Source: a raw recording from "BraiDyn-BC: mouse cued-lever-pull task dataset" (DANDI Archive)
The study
An open collection linking wide-field calcium imaging of mouse cortex to behaviour. Over 15 sessions, water-restricted, head-fixed mice learned to pull a lever with the right forelimb within 1 s of a tone and hold it for a water drop. Mice were also imaged at rest and under anaesthesia with sensory stimulation.

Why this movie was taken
It is one of many recordings, not chosen for what it shows: training day 13, female VG1-GC#119 (VGluT1-Cre::Ai162, 173 days old), awake. GCaMP6s in excitatory neurons reports population calcium, not single cells, through the intact skull. Olfactory bulbs top, visual cortex bottom, left hemisphere left. Left panel: blue-excited fluorescence, fixed contrast. Right panel: blue minus violet dF/F against each pixel's 25th percentile in the clip, -6.9% (black) to +21.7% (white); some blood-flow signal remains on vessels. Excerpt 0-59.4 s, 199 frames, 9 raw frames averaged in each (about 0.3 s). Motion-corrected; no bleaching correction; scale not recorded. Tones at 3.8, 25.7, 35.9 s, each followed by a successful pull; water at 4.0, 26.1, 36.9 s. Further pulling and licking bouts occur between trials, including 9.7-15.9, 17.7-21.9 and 42.5-56.4 s.

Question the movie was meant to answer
How does activity across dorsal cortex vary over time and region in relation to tones, lever pulls, licking, reward and body movement?

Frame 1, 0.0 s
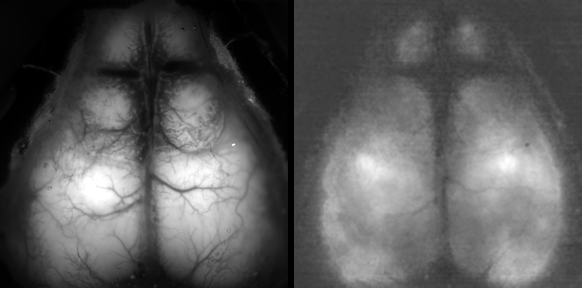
The system is the dorsal cortex of an awake, trained mouse, seen through intact skull from the olfactory bulbs back to visual cortex, with the hemispheres separated by the midline sinus. Excitatory neurons carry GCaMP6s, which brightens as spiking and synaptic input raise calcium. Each spot pools many cells and much neuropil, and the indicator's slow decay, a second or so, smears brief events. From other work, a tone drives auditory cortex at the lateral edge of such a view, motor and limb somatosensory areas cooperate in a reach or pull, and movement and arousal recruit much of the cortex. The recording asks how these regional signals line up with cue, right-forelimb pull, licking and water; a right pull should engage left sensorimotor cortex most directly.

Now, 3.8 s before the first tone, the cortex is already active. Most of it sits above its own low baseline, with a strong focus in each hemisphere at roughly the forelimb somatosensory area, and moderate activity in posterolateral, probably visual, cortex. Frontal and medial posterior cortex are quieter. The near symmetry suggests bilateral limb or postural input, or spontaneous coupling across the callosum, rather than a one-sided pull. A single frame cannot separate these, or show whether activity is rising or falling.

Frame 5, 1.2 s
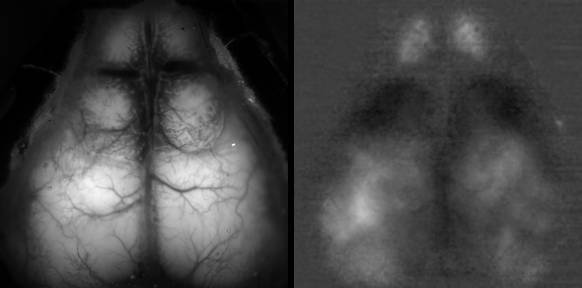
The cortex is withdrawing from its active state, and the front leads. Lateral frontal cortex, probably including anterolateral motor areas, weakens in both hemispheres by 0.3-0.6 s and is clearly below its own low baseline by 0.9 s. Somatosensory cortex holds on longer, then drops steeply between 0.9 and 1.2 s. No tone has sounded, so this is spontaneous or movement-related, perhaps the end of a bout of limb or facial movement. Loss of shared excitatory drive, with calcium being cleared, would explain the fall; leftover blood-volume signal may deepen the frontal dip.

The decline is not uniform. The right forelimb-area focus fades to a weak patch, while the left hemisphere keeps its strongest activity more posterolaterally, probably in whisker barrel cortex, so the early symmetry breaks. The olfactory bulbs brighten at 0.3-0.9 s as frontal cortex falls, then partly subside. Mitral and tufted cells may be responding to a change in sniffing, which these frames cannot confirm.

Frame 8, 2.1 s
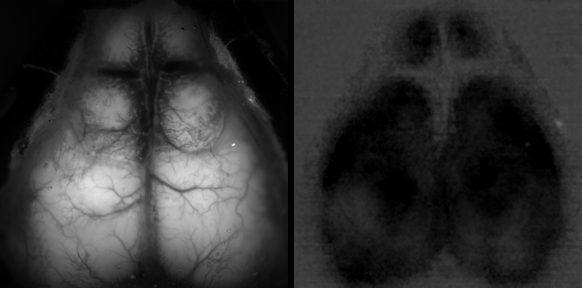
The cortex completes its withdrawal and enters a widespread trough. By 2.1 s nearly all of both hemispheres lies below its own low baseline, so excitatory populations have lost much of their shared drive. The fall is steep by 1.5 s and continues to 2.1 s, a pace that fits reduced firing seen through GCaMP6s's slow decay. The left, probably barrel, focus outlasts the rest but also fades, so it was a lingering part of the earlier active state. Limb somatosensory areas, active at the start, now hold paired deep dips, and lateral frontal cortex is equally low.

The olfactory bulbs swing from above to below baseline, so their brief activation has ended. Tissue along the anterior midline and between bulbs and cortex changes far less, arguing against a simple dimming of the light. The mouse has probably settled into stillness before the tone, though its behaviour is not visible; incompletely corrected blood-volume rise after the active bout could deepen the trough.

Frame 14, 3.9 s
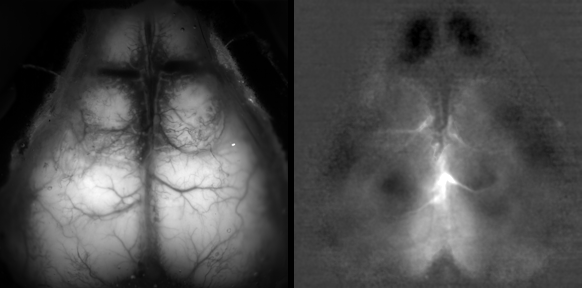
Frontal cortex breaks the trough before any cue: both lateral frontal areas, probably including anterolateral motor cortex, surge together by 2.4 s. By 2.7 s the active state has extended along medial frontal cortex and into retrosplenial cortex, while limb somatosensory areas stay suppressed. The frontal burst largely fades by 3.3 s. Retrosplenial and adjacent midline cortex dip, then strengthen again at 3.6 s, still before the tone. This front-first, bilateral sequence is therefore spontaneous, linked to movement that touched neither lever nor spout, or perhaps anticipatory, and it weakens my suggestion that the mouse was simply settling.

At 3.9 s, as pull and water follow the tone, retrosplenial cortex is the most active cortical region, about 11% above its low baseline. Frontal, limb and lateral areas climb out of their dips only to about baseline, with no left advantage. Cue and movement are too close together here to separate. The brightest signal follows the midline sinus and its draining veins, so it probably reflects displaced venous blood or brain movement rather than neuronal firing, and its scattered light may inflate the neighbouring cortex. The olfactory bulbs remain low.

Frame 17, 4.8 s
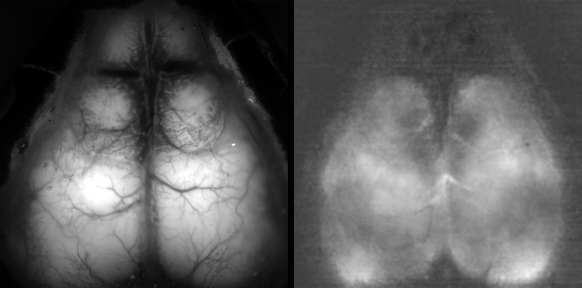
The cortex switches within about 0.3 s from a midline-dominated state to broad activation, just after the tone, as pulling and licking begin around water delivery. By 4.2 s nearly all of both hemispheres stands above its low baseline while the midline venous signal falls sharply. This speed and breadth fit shared excitatory drive from movement, reward and arousal, not an auditory response alone, and no isolated auditory focus stands out.

A right lateral sensorimotor focus appears first. Lateral frontal cortex strengthens by 4.5 s, and by 4.8 s the left limb somatosensory region, still near baseline at 3.9 s, becomes a broad active band reaching toward the midline. It catches up with the right side rather than exceeding it: the two forelimb areas stand at about 15 and 16%. Feedback from the right forelimb on the lever may contribute, but licking, posture or the other limb must drive the right hemisphere too. GCaMP6s's slow kinetics blur this order. Far posterior cortex, probably visual, also climbs, perhaps through arousal, whereas small medial frontal patches lag. The olfactory bulbs recover toward baseline, possibly as sniffing changes.

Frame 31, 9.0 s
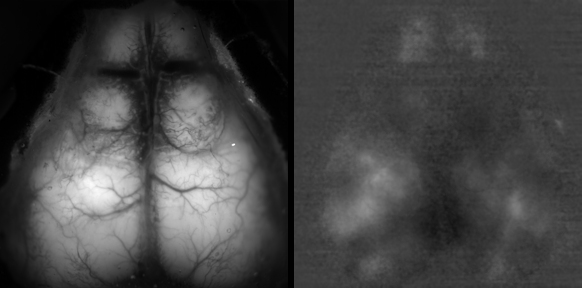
After the reward, the cortex narrows its broad activation into sustained sensorimotor activity that lasts as long as the mouse works the lever and licks, then shuts most of it down. Pulling continues to 6.4 s and licking to 7.6 s. Posterior, probably visual, cortex fades from 5.4 to 7.5 s while the limb somatosensory regions stay high. The right lateral focus leads at 5.4 s and holds near 18%; the left region strengthens from 6.0 s and reaches about 22% at 7.2–7.5 s. That left peak comes after the last pull, so lever contact alone cannot supply it; continued licking, postural adjustment or grooming could.

Between 7.5 and 9.0 s, just after licking stops, the active state collapses. Frontal cortex falls early, and the midline venous signal, which also blinked off for one frame at 6.6 s as pulling ended, is gone by 8.4 s, consistent with the end of movement or its vascular effects. Retrosplenial cortex drops below its low baseline, while a left band reaching probable barrel cortex lingers, as before the first trough. The olfactory bulbs again brighten as frontal cortex falls, perhaps through altered sniffing.

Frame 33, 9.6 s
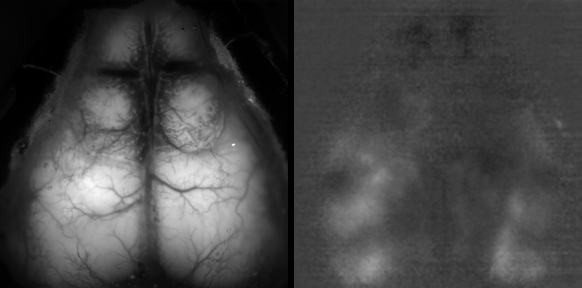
The cortex is redistributing activity rather than sinking into a second uniform trough. Posterior, probably visual, cortex rises in the left hemisphere from 9.3 s and in both by 9.6 s, with the right patch extending forward toward a lingering lateral parietal focus. Meanwhile the left limb-area activity thins to a narrower band that reaches probable barrel cortex, and part of the right sensorimotor cortex falls below its own low baseline by 9.3 s.

Retrosplenial cortex stays in its dip at 9.3 s, then refills to about baseline by 9.6 s, so excitatory drive may be returning along the posterior midline. The next pulling and licking bout is listed from 9.7 s. The early left posterior rise precedes it and could reflect arousal, body movement, visual input or a spontaneous event; the stronger rise at 9.6 s overlaps pull onset, so the two cannot be ordered. Frontal cortex has not surged, unlike the front-first episode at 2.4 s. The olfactory bulbs lose their brief activation within 0.3 s and fall below baseline by 9.6 s, repeating their earlier swing, perhaps with sniffing.

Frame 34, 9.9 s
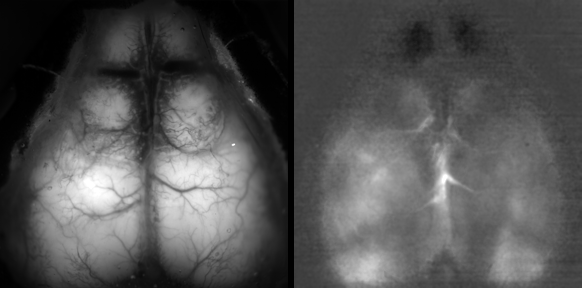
The cortex enters a broadly active state as the listed pulling and licking bout begins at 9.7 s. Excitatory populations rise together across both hemispheres within about 0.3 s: the left limb-to-barrel band spreads into a wide sensorimotor field, the right sensorimotor dip refills, and both posterior, probably visual, areas strengthen further. Frontal cortex gains only modestly. No tone sounds here, so this widespread recruitment does not need the cue; movement and arousal are the likelier drive. The left-sided breadth fits right-forelimb use, but it builds on activity already there.

The midline sinus and its draining veins brighten abruptly, repeating the pattern at 3.9 s. Its return with movement onset supports a mechanical or vascular origin: bracing or straining may shift venous blood or brain tissue, changing light absorption over these dark vessels. The olfactory bulbs fall further below baseline while cortex rises, perhaps from altered sniffing, displacement or blood volume.

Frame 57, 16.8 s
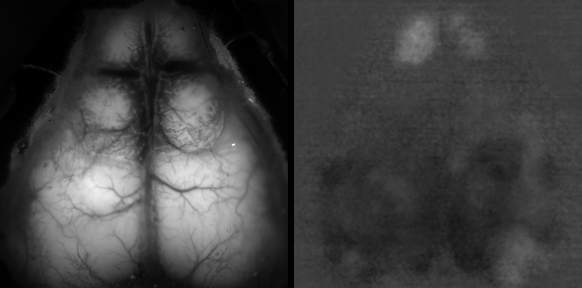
The cortex sustains a bilateral active state through the pulling and licking bout, then loses it at the bout's end. By 11.1 s the right sensorimotor cortex has joined the left, and by 12.3 s its limb-area focus is at least as strong. One-sided right-forelimb drive therefore cannot explain the state; licking, posture and arousal probably contribute. Activity then thins: posterior, probably visual, cortex weakens by 14.4 s while limb somatosensory areas persist, suggesting continued bodily input. Pulling and licking stop at 15.8–15.9 s, and by 16.8 s most parietal and medial cortex lies below its low baseline, except a right posterior patch. Lost shared drive probably dominates, with residual blood-volume signal possible.

The midline venous signal falls when pulling and licking pause around 12.3 s and returns sharply at 12.9 s as licking resumes, yet is absent again at 14.4–15.3 s while both actions and cortical activity continue. That favours intermittent straining or displacement over firing. The olfactory bulbs brighten by 11.1 s and peak near 10% at 12.9 s, just after the pause, then stay modestly active, more so on the left. Their activation does not require the frontal decline I linked it to earlier; altered sniffing remains possible.

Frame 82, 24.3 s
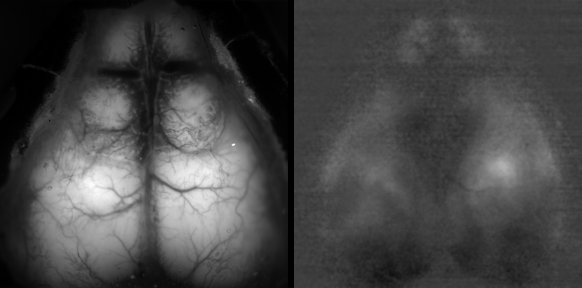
The cortex alternates between sensorimotor and posterior states as pulling and licking stop and start. A brief, modest activation at 18.0–18.3 s accompanies a pull and licks at 17.7–18.2 s. In the pause that follows, limb somatosensory cortex sinks and both posterior, probably visual, areas take over, building to a sharp burst at 19.8 s of about 21% on the left and 13% on the right. Retrosplenial and medial frontal cortex, probably secondary motor, join weakly at 19.8–20.1 s while limb and anterolateral areas are deeply suppressed. The burst is gone by 20.4 s. That selectivity favours regional drive and regional loss, perhaps visual input or a spontaneous event during inaction, over uniform dimming; blood volume may deepen the dips.

When pulling and licking resume at 20.8–21.9 s the pattern reverses: both limb foci and lateral frontal cortex become active while posterior cortex falls low. Most cortex subsides by 23.1 s. Licking at 23.1–23.8 s then brings back bilateral sensorimotor activity, strongest in the right limb area, which reaches about 13% at 24.0 s and outlasts the left at 24.3 s, perhaps with left-limb or postural input. The midline venous signal rises with each contact episode, fitting intermittent straining.

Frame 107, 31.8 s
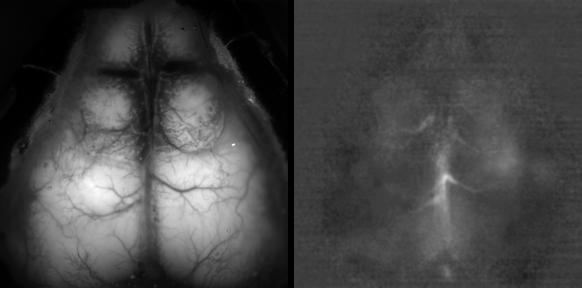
The cortex repeats the sequence of the first rewarded trial: pre-pull limb suppression, broad activation, then a shift to sensorimotor areas and decline. At 25.5 s, just before the tone, both limb somatosensory areas hold deep dips while retrosplenial cortex is spared, so the right focus at 24.3 s was transient. Reduced limb input during quiet waiting could explain this; in self-paced lever pulling, cortical activity also dips before the pull [PMC9671502]. By 26.7 s, after pull and water, frontal and anterolateral cortex are strongly active on both sides, which fits licking and orofacial drive better than the right pull alone.

The left forelimb area leads at 27.0–27.9 s, as contralateral feedback from the pull would predict, but by 28.5 s bilateral limb and parietal foci stand out. The left fades by 29.4 s although pulling is recorded to 30.0 s, while the right forelimb focus persists, so lever contact alone does not set this activity. Medial frontal cortex falls below its low baseline by 30.6 s. The olfactory bulbs stay bright through 30.0 s as cortex declines, perhaps with altered sniffing.

At 31.2 s retrosplenial and medial frontal cortex brighten while limb areas stay low. By 31.8 s, during a short pull and licks, the midline venous signal has returned with little cortical activation, strengthening the case for a vascular or mechanical source.

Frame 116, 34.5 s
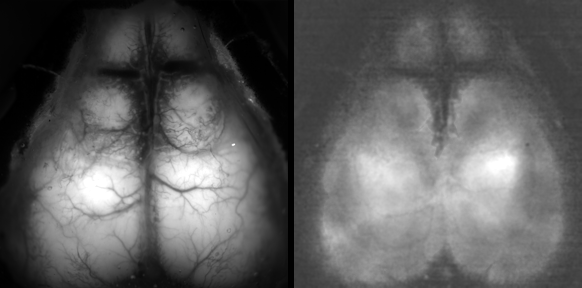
The cortex switches from an isolated visual-area event to broad sensorimotor activation, all before the 35.9 s tone. Both posterior, probably visual, areas ignite together between 32.4 and 32.7 s, the left more extensively, just after a short pull and licking stop at 32.0 s. Meanwhile limb somatosensory areas sink, reaching deep dips by 33.0 s as the lingering right focus fades. Such a sharply bounded, paired burst, like the one at 19.8 s, suggests shared visual or thalamic drive, or a spontaneous event, rather than general arousal. It is largely gone by 33.6 s, a quick fall for GCaMP6s that may include blood-volume or movement effects.

Licking at 33.2–34.0 s brings the next change: the midline venous signal starts up by 33.3 s, and limb areas and frontal cortex rise from 33.6 s. By 34.5 s nearly all cortex is active, with limb foci strongest, especially on the right, and the olfactory bulbs have brightened again. No cue, pull or reward is needed for this state. It keeps growing after the last lick, so limb or postural movement and arousal probably add to the orofacial drive. The venous signal leads the broad rise by no more than 0.3 s, so straining at movement onset is plausible here.

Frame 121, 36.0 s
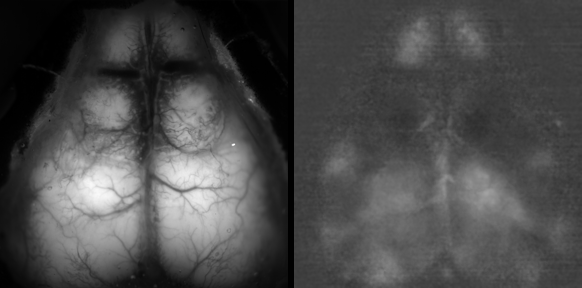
The cortex peaks and then sheds most of its broad activation around the 35.9 s tone, the front falling first. Both forelimb areas are strongest at 34.8 s; frontal cortex weakens from 35.1 s, is near baseline by 35.7 s and just below it in places by 36.0 s. Parietal and limb-related foci fade more slowly, retreating toward the midline and rear. This suggests that motor drive ended before bodily feedback, though slow calcium clearance also prolongs activity. The last recorded licks ended at 34.0 s, so the fall follows a return to inaction and was under way before the tone.

A strong left posterolateral focus, perhaps auditory or barrel-adjacent cortex, peaks near 34.8 s and fades before the cue, so the task tone did not evoke it. At 36.0 s small paired lateral patches, possibly face or secondary somatosensory cortex, remain as their surroundings fall; no new auditory response is clear.

Limb areas are still above baseline when the tone sounds, so the suppression seen at earlier tones is not a fixed response to waiting for the cue. The midline vein stands out at 36.0 s only because neighbouring cortex darkens; its own signal is falling. The olfactory bulbs peak during the frontal decline, about 1.4 s after the last licks, then fade.

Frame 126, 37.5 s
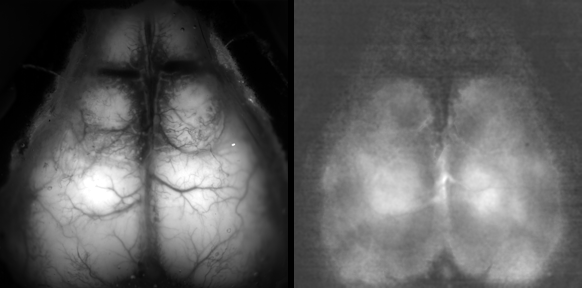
The cortex lets its earlier decline run on through the third tone, then activates broadly as pulling, licking and water begin together at 36.9 s. For about 0.7 s after the cue, lateral frontal and anterolateral areas sink further, forming bilateral dips by 36.6 s that are strongest on the right, and both forelimb areas fall just below baseline, so some suppression precedes this pull too. The right posterior, probably visual, and right parietal cortex stay active while the left falls. The mouse waits about 1.0 s before pulling, so the cue is better separated from action than in the other trials: the tone alone does not trigger the broad state, which favours pulling, reward and licking. The dips may reflect withheld movement, or simply the tail of a fall that began before the tone.

At 36.9 s the midline venous signal surges to about 20% as medial and right parietal cortex rise; by 37.2 s nearly all cortex is active. By 37.5 s bilateral limb and parietal foci dominate while the venous signal subsides, consistent with bodily feedback. The olfactory bulbs dip, then recover.

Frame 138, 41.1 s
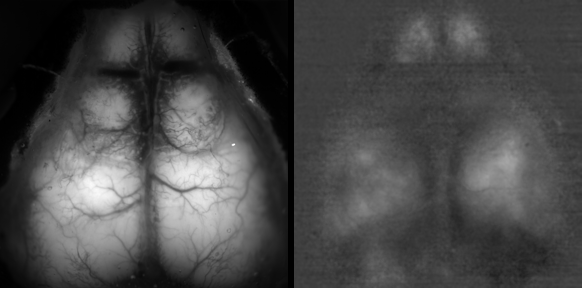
The cortex again narrows its post-reward activation to the limb somatosensory areas, as after the first two rewards, and holds them while the mouse keeps pulling to 40.0 s and licking to 40.2 s, after which they fade. Medial frontal cortex falls by 38.1 s, and posterolateral, probably visual, cortex follows by 39.3 s, with the right side below its low baseline by 40.5 s. Such selective persistence fits continuing bodily input from lever contact, licking and posture, beyond slow GCaMP6s decay alone.

Within the right hemisphere, the strongest activity sits in a compact medial focus, possibly hindlimb or trunk cortex, through 39.9 s, then moves to a more anterolateral, probably forelimb, site from 40.2 s as the contacts end. This suggests a change in the body part providing input. The left fades more by 41.1 s, so right-forelimb feedback is not the dominant late drive.

The midline venous signal flares to about 20% at 39.6–39.9 s and vanishes by 40.5 s; the limb foci rise by only 3–5% with it and then outlast it, again separating it from firing. The olfactory bulbs brighten from 39.0 s, possibly with altered sniffing, and remain active.

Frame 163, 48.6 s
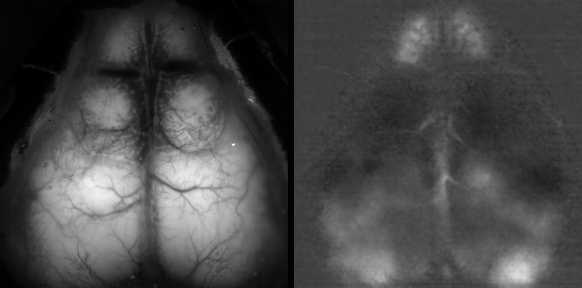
The cortex cycles through several states between 42.5 and 48.6 s because the mouse pulls and licks in short episodes with pauses, and its excitatory drive follows each episode. Just as pulling begins, at 42.3 s, both limb somatosensory areas hold deep dips. They are active by 43.5 s, at the end of a 42.5–43.4 s pull, while posterior, probably visual, cortex stays low, which fits returning limb input. In the pause, frontal, anterolateral and limb areas sink, all below baseline at 45.0 s. They join a broad activation by 46.2 s, during the 45.5–46.6 s pull and licks. Strong limb and lateral parietal activity then dominates at 47.4 s, after the contacts have stopped; body movement is high at 46–48 s, so bodily feedback probably continues.

By 48.6 s frontal cortex is below its low baseline and paired posterior foci dominate, the right strongest, with a small right parietal focus. This resembles the posterior state at 19.2 s, and visual input, arousal or spontaneous coupling could drive it.

The olfactory bulbs are bright about a second after each episode ends, at 44.4–45.0 s and 47.4–48.3 s, whether cortex is suppressed or active, perhaps through sniffing. The midline venous signal flares at the start of each episode, at 42.6, 45.6 and 48.6 s, across different frontal states.

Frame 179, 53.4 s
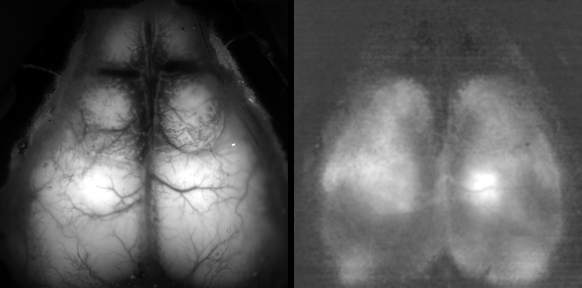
The cortex swings through a complete active-trough-active cycle that follows the mouse's pulling and licking. The posterior state gives way by 49.5 s to broad frontal, limb and parietal activation during a 48.8–50.2 s pull, which narrows to sensorimotor areas at 50.1 s. By 51.0 s, after pulling and licking stop, frontal cortex has faded and posterior cortex is below its low baseline, leaving a compact right medial parietal focus, possibly hindlimb or trunk cortex. Nearly everything has fallen by 51.9 s, with limb and lateral areas deepest around 52.2 s. No lever or spout contact is recorded in this trough, so a pause probably removes shared drive; residual blood volume may deepen the dip.

A right posterior, probably visual, focus reappears first, at 52.2–52.5 s; then both hemispheres ignite by 53.4 s, just after a pull and licks at 52.6–53.2 s. That 0.9 s reversal fits synchronous recruitment by renewed movement and arousal. The same right parietal site is now strongest, so left-body or postural input is likelier than the right pull alone.

The olfactory bulbs brighten to about 7% at 50.7 s, soon after the contacts end, then fall with cortex and recover only towards baseline, so their drive is not fully separate from the cortical cycle.

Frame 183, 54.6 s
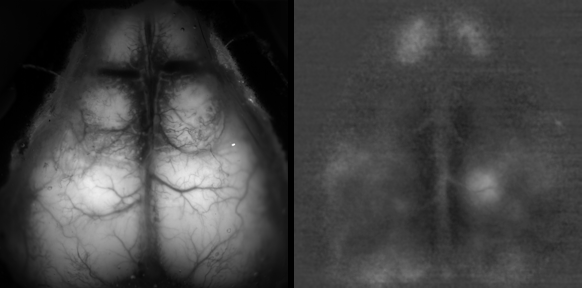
The cortex sheds its broad activation within about 0.9 s, leaving one persistent right medial parietal focus. The shared state holds through 53.7 s, then frontal cortex weakens first, falling to near baseline by 54.3 s as both lateral parietal areas thin. By 54.6 s the left sensorimotor field is almost gone and medial cortex, including retrosplenial, is below its low baseline. The right focus dims but stays compact in the same place, so a local population, possibly hindlimb or trunk cortex, may keep receiving input from the left body after movement- or arousal-related drive wanes. Stronger starting activity, about 18% at 53.4 s, and slow calcium clearance could also prolong it. Pulling ended at 53.0 s and licking at 53.2 s, so the fall follows the end of both actions by roughly half a second to a second and a half, as expected for drive that stops with movement and an indicator that decays slowly.

The olfactory bulbs start rising at 53.7 s, while cortex is still fully active, and are bright by 54.0 s. Their activation therefore precedes most of the cortical fall, perhaps through altered sniffing. The midline vein stands out mainly because neighbouring cortex darkens.

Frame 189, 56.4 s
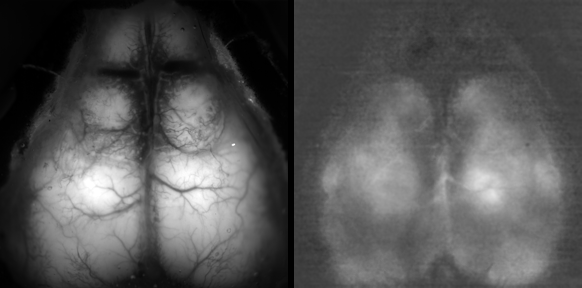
The cortex goes through another trough and recovery, this time with the midline leading and a pull driving the rebound. The right medial parietal focus nearly vanishes by 55.2 s as limb and lateral areas on both sides sink deeply, with no lever or spout contact recorded, so its persistence at 54.6 s owed more to slow calcium clearance, or to briefer input, than I suggested. At 55.5 s retrosplenial and adjacent medial cortex brighten on both sides while lateral cortex stays suppressed, as at 3.6 and 31.2 s, again shortly before movement. This may reflect drive opposed to sensorimotor activity, though the midline brightening could include a vascular component.

The venous signal flares at 55.8 s, as the mouse starts to pull and lick, and lateral dips refill; by 56.1 s sensorimotor and frontal cortex are broadly active, with paired lateral foci, possibly face or secondary somatosensory cortex. This order again fits straining at movement onset. The same right parietal site is strongest by 56.4 s, suggesting repeated left-body or postural input.

The olfactory bulbs lose most of their brightness within 0.3 s, fast for GCaMP6s, so displacement or blood volume probably contributes alongside any sniffing-related activity.

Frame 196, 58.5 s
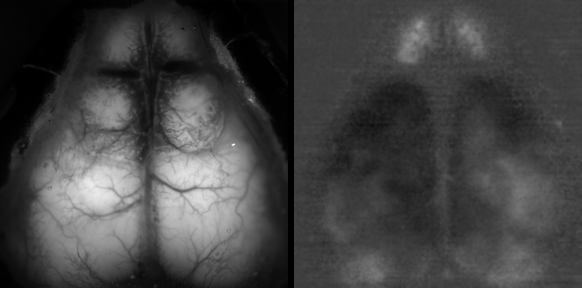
The cortex sheds its active state after pulling and licking end at 56.4 s, passing activity backward and sideways before it falls. It stays broadly active for more than a second longer, and body movement, strongest of the clip at 56–58 s, probably sustains it. The left limb somatosensory region catches up with the right parietal focus by 56.7 s, so the left-body bias was brief and bilateral bodily feedback is likelier. By 57.6 s lateral frontal cortex has faded, while retrosplenial cortex fills in and bands run from the limb areas to paired posterolateral foci, probably barrel-adjacent or auditory cortex. No tone is listed here, so whisking, self-made sound or spontaneous spread could drive them.

Lateral frontal areas form clear dips by 58.2 s. By 58.5 s most of the left hemisphere is below its low baseline, leaving right lateral parietal and weak paired posterior activity. Motor drive probably ends before sensory input, with slow calcium clearance adding to the lag.

The olfactory bulbs rise from 56.7 s, before the frontal fall, peak at 57.6 s, about 1.2 s after the contacts end, and then fade, perhaps with sniffing. The midline venous signal drops away by 56.7 s while sensorimotor activity persists.

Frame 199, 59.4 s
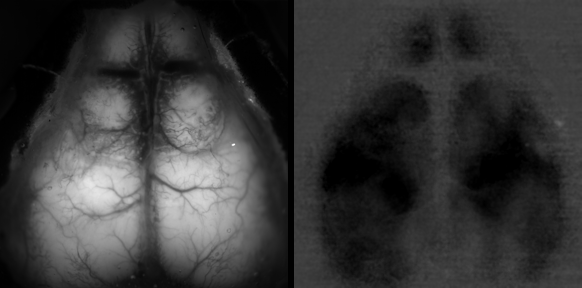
The cortex completes its withdrawal after the pulling and licking bout, ending in a bilateral trough deepest in sensorimotor areas. The left leads: its lateral sensorimotor cortex is already low at 58.8 s, while right lateral parietal and both posterior, probably visual, foci are still fading. By 59.1 s those foci have gone, and the right limb-area dip then deepens and widens to match the left at 59.4 s. Loss of bodily input during a pause probably removes the shared drive, with slow calcium clearance shaping the descent and residual blood volume perhaps deepening it.

Retrosplenial and adjacent medial posterior cortex instead recover towards baseline as limb areas sink, the same opposition seen at 25.5 and 55.5 s. No midline venous flare occurs, so here the recovery probably reflects excitatory activity more than a vascular effect.

The olfactory bulbs dim gradually, then drop below baseline between 59.1 and 59.4 s, after most of the cortical fall, so the two are only loosely coupled.

